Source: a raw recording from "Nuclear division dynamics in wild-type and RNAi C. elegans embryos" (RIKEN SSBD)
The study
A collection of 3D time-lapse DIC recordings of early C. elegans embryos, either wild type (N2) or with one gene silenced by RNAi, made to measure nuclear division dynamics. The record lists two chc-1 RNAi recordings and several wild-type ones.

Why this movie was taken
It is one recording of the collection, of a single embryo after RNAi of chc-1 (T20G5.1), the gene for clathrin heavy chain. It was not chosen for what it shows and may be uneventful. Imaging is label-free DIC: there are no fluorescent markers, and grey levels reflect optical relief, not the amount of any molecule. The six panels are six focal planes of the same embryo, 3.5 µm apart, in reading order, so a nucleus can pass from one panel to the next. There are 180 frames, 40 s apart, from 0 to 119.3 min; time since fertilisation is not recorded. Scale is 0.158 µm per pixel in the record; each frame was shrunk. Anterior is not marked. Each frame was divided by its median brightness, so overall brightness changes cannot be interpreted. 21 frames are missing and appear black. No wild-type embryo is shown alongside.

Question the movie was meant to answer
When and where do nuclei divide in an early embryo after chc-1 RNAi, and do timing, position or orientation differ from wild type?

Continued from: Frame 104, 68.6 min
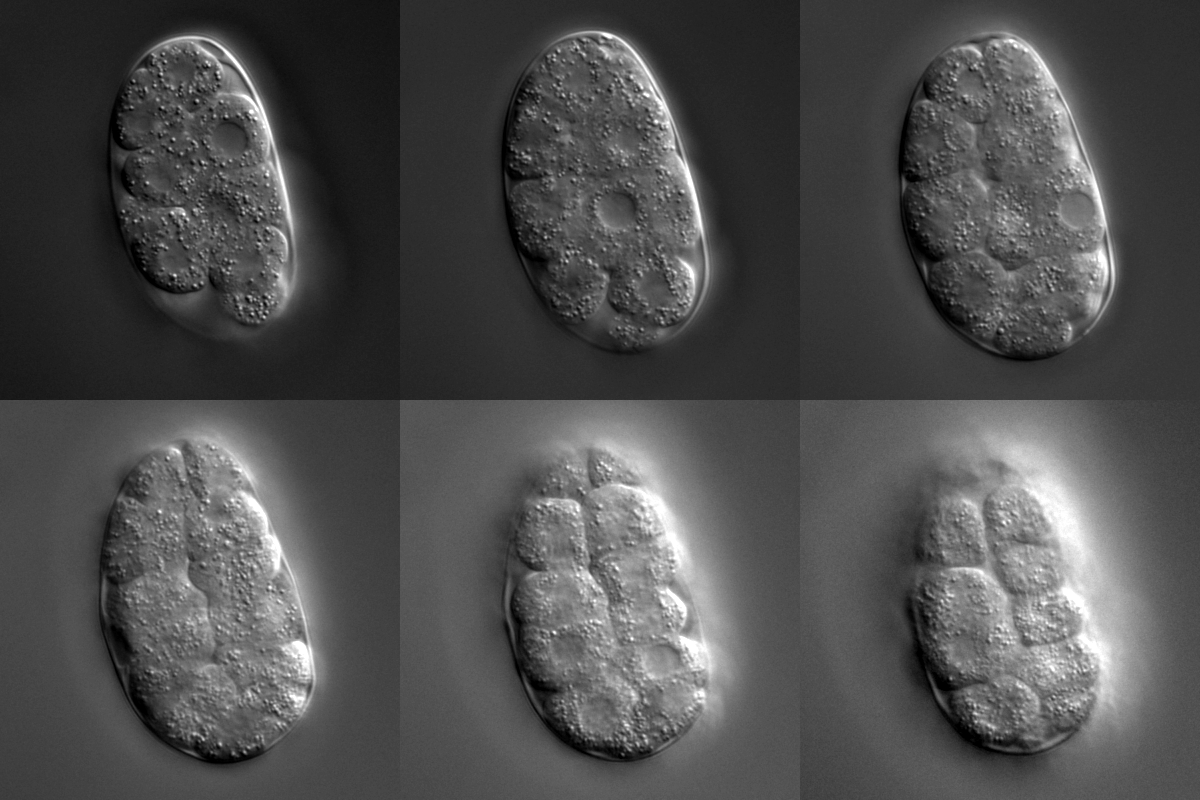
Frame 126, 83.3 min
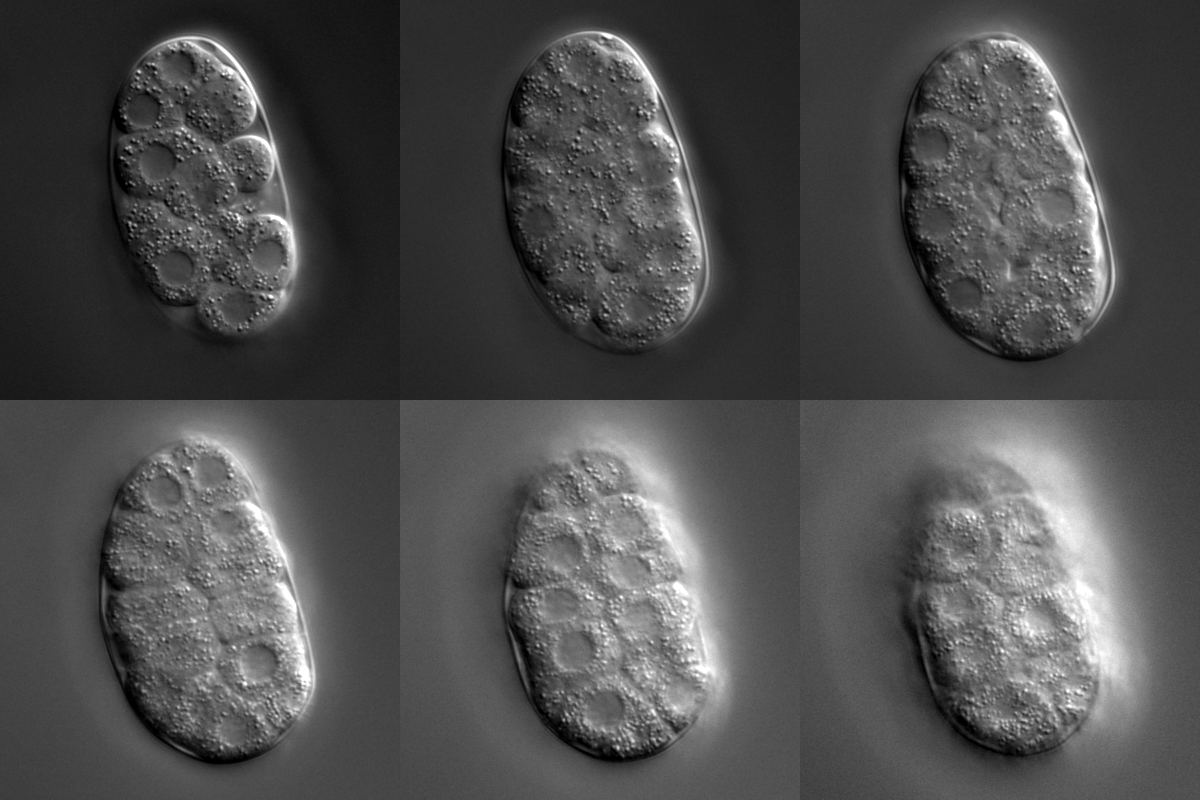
The embryo has rebuilt its AB nuclei and started dividing its MS cells, passing through about 24 cells. The sixteen-descendant AB generation is marked by many small nuclei by 71.3–73.3 min; those visible swell and remain bounded at 83.3, so the next AB mitosis has not begun.

MSa and MSp have clear nuclei until 78.6 min, fade at 80.6 and are gone by 83.3, probably through near-synchronous envelope breakdown, about 25 min after MS's. Clefts beside MSa, where a rounded lobe withdraws from the ventral eggshell, suggest cytokinesis, but closure is unproven.

Large nuclei, probably Ea's and Ep's, persist in the third and fourth planes. In wild type, E daughters acquire a gap phase and ingress near this stage. Ea's probable nucleus now lies farther from the ventral surface, perhaps early ingression, although pressure from rounding MS cells could also displace it.

A small posterior-ventral cell, visible from about 71 min, may be a P3 daughter. Division and nuclear reassembly thus continue despite the RNAi.

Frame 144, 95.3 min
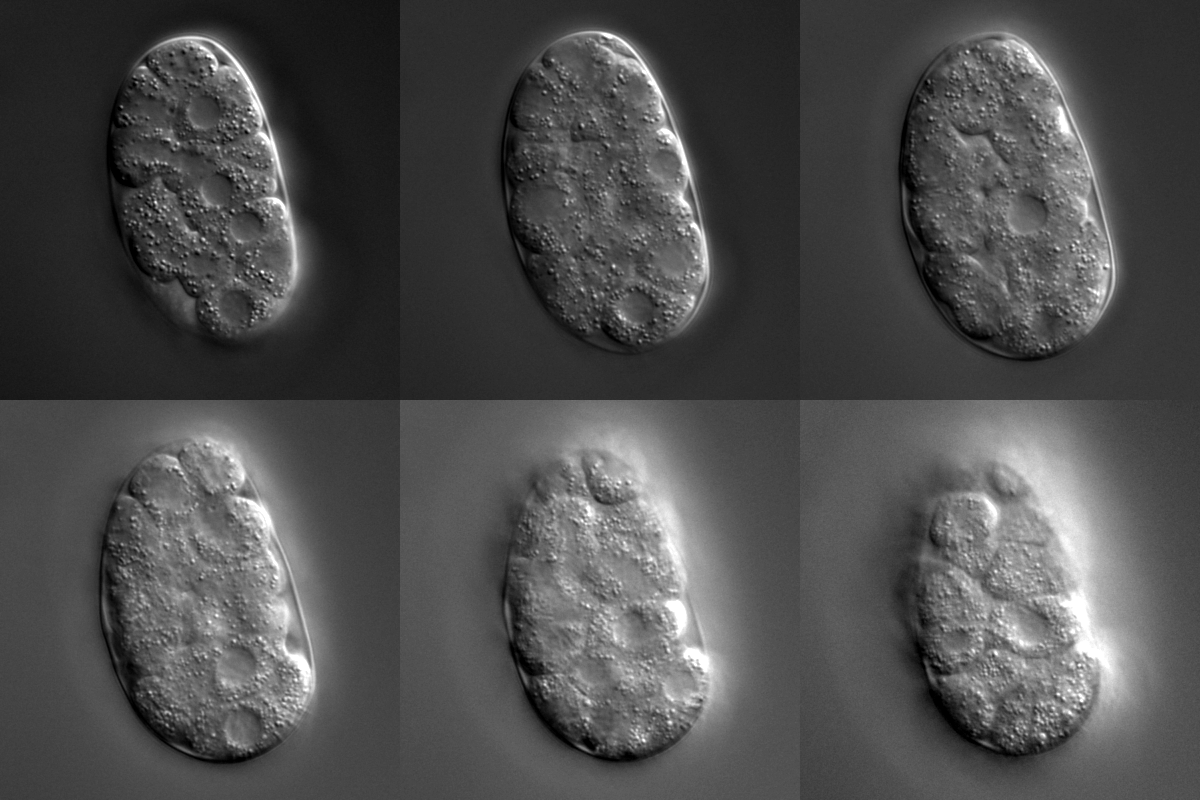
AB's sixteen descendants are entering their next mitosis, heading toward 32 AB cells and an embryo of just over 40 cells. Dorsal nuclei in the deepest plane lose their outlines in turn, from about 89.3 to 93.3 min, roughly 23 to 27 min after the previous AB breakdown. The AB cycle is therefore lengthening and its synchrony loosening, as in wild type. By 95.3 min an anterior-dorsal AB cell has rounded up with a crisp edge, and new clefts open between dorsal cells in the first and third planes, probably from mitotic rounding and cleavage. Some anterior nuclei are still bounded, so the wave is unfinished.

C's presumptive daughters join it. The nuclei that stayed bounded behind ABpl's progeny through the previous AB wave are still present at 91.3 min and lost by 92.7, about 31 min after C's own breakdown, so Ca and Cp have probably entered mitosis nearly together. Clear nuclei also lie on the ventral side where MSa and MSp had lost theirs, supporting completed MS divisions.

Ea's probable nucleus stays bounded and moves about 5 µm further inward, a tenth of the egg's length; Ep's shifts less. This continued movement strengthens the case for early gastrulation, which in wild type apical actomyosin constriction drives. Crowding could still contribute, and no covering of the E cells is resolved.

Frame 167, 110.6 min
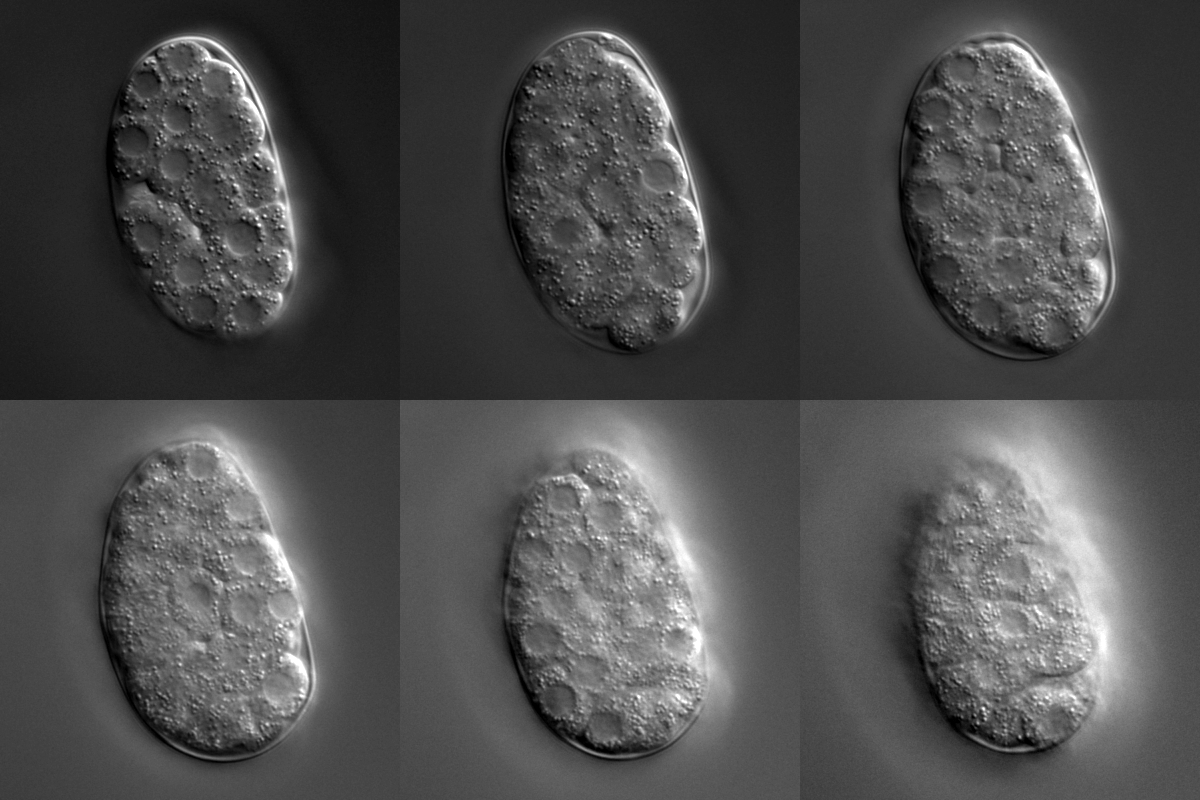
AB's descendants complete the mitotic round begun before 95 min and settle into interphase, bringing AB toward 32 cells. By 98.0 min transverse boundaries split the deepest plane into a stack of small cells. Small nuclei then re-form, swell and stay bounded through 110.6, while the crisp cell edges soften, probably as mitotic cortical tension falls and adhesive contacts widen.

The E daughters are probably entering mitosis, one after the other. Ea's nucleus stops moving inward by about 97 min and loses contrast gradually from about 102 to 104 min, whereas Ep's stays clearly bounded until 106.7 and is lost by 108.0. Envelope breakdown would put their cycles near 47 and 51 minutes, about twice AB's latest one, consistent with wild-type E's added gap phase. Ea may lead by a few minutes, though its fading leaves the moment uncertain. Their deep position before this fits ingression first, although covering and E cytokinesis remain unresolved.

At the posterior end, a large nucleus that had stayed bounded through the AB wave loses definition near 100 min, and two smaller ones occupy the first plane there by 110.6. This is probably the division of a C or D descendant, though the lineage was not traced. Lineage-specific timing thus persists despite the RNAi.

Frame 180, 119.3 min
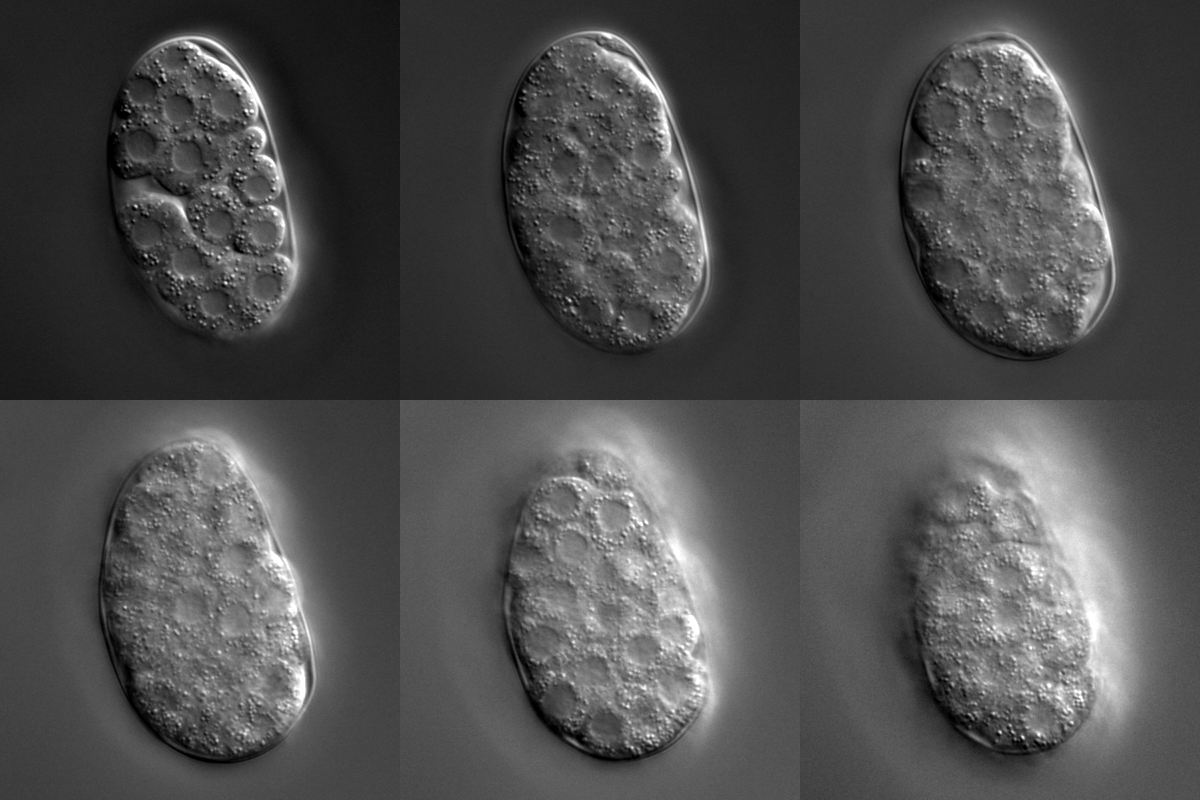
The embryo stays largely in AB interphase while cells on its ventral flank complete another division. In the first plane, a ventral cell with one large nucleus at 110.6 min is rounded and sharp-edged by 113.3; small neighbouring cells occupy its place by 116.6 and have distinct nuclei by 119.3. These are probably MS granddaughters dividing, about 30 min after the MSa/MSp round, though their lineage was not traced.

Most visible AB nuclei enlarge and remain bounded at least 26 min after their last breakdown, so this cycle is at least about as long as the previous one. At the posterior pole a cleft closes by 113.3 min and a nucleus becomes clear beside it, while a dorsal cleft in the first plane widens, probably through local changes in tension and adhesion.

Two deep nuclei in the fourth plane could be E daughters, but E cytokinesis remains unproven. The recording ends without evident division arrest; subtle timing defects and RNAi efficacy cannot be judged without wild type or a clathrin readout.

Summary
The chc-1 RNAi zygote partitions its cytoplasm into founder cells with different division clocks. In other work, PAR polarity sets the early asynchrony, while centrosomes, cortical forces and cell contacts set the division axes.

The pronuclei were joined at 0 min. The clear zone lengthened along the long axis by 2.0 min, probably with the spindle, and deep furrows were cutting a larger AB from a smaller P1 by 4.7. AB furrowed at 18.7–19.3 min and P1 at 21.3–22.0, giving the four-cell rhomboid seen at 28.7. ABa and ABp divided with a left-right skew from about 33 min, EMS at about 39 and P2 at about 43. Later AB nuclear breakdowns came at 46–48, 65–67 and 89–93 min, so the AB cycle lengthened and lost some synchrony. MS divided at about 57 min, E at 58–59 and C at 63–64; C's presumptive daughters entered mitosis near 92. Two nuclei, probably Ea's and Ep's, stayed bounded past 100 min, Ep's until about 107; at least Ea's moved inward, some 9 µm from 65 to 97 min, probably in early gastrulation. By 119.3 min many small nuclei were present and no arrest was evident.

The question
The movie answers this partly. It shows when and roughly where early nuclei divide: frames from 14.7–22.0 min establish AB before P1, 31.3–43.3 AB cells before EMS and then P2, and 46.0–64.0 AB cells before MS, E and C. Missing frames and 3.5 µm focal steps widen the estimates; first anaphase onset was not captured, and late lineages are inferred without tracing. Two wild-type recordings of the same collection, read by eye in the same way, show a similarly unequal first division, AB furrowing about 2 min before P1, and a rhomboid four-cell stage, so no gross difference in order or early axes is evident. Timing may differ: from zygote furrow to AB furrow took about 14.6 min here and 12–13 in those two; from AB furrow to the ABa and ABp clefts took about 15.4 and 13–14. A slowing of 10–20% could come from the RNAi, but also from temperature, which is not given here. Exact positions and angles were not compared. Nor does the movie show how much clathrin was lost, so near-normal division may reflect weak RNAi.

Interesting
1. ABar's granule-poor zone looked transverse at 48.7 min, yet its daughter nuclei lay anterior-posteriorly by 51.3. The spindle may turn late, perhaps guided by Wnt from C, or ABar may be pushed into space left by ABal. The final axis is fairly certain, the turning is not. Imaging tubulin with chc-1 RNAi, with and without C contact or MOM-2/Wnt, would separate these.

2. ABa and ABp skewed in the same sense at 33.3–34.7 min. Chiral cortical flow may therefore survive reduced clathrin. The skew is clear, but its normal handedness depends on focal order and image orientation. Labelled myosin flow and confirmed clathrin depletion would test this.

3. The collection's other chc-1 embryo fared differently. It needed about 20 min from zygote furrow to AB furrow, and had visibly fewer, larger cells some 87 min after its first furrow than this embryo had at the same age. Clathrin loss may slow cycles in proportion to its depth, making this embryo a weak case, or that embryo may have been colder or unhealthy. The slowness is clear, its cause is not. Measuring clathrin and division times in the same embryos, at one temperature, would decide.

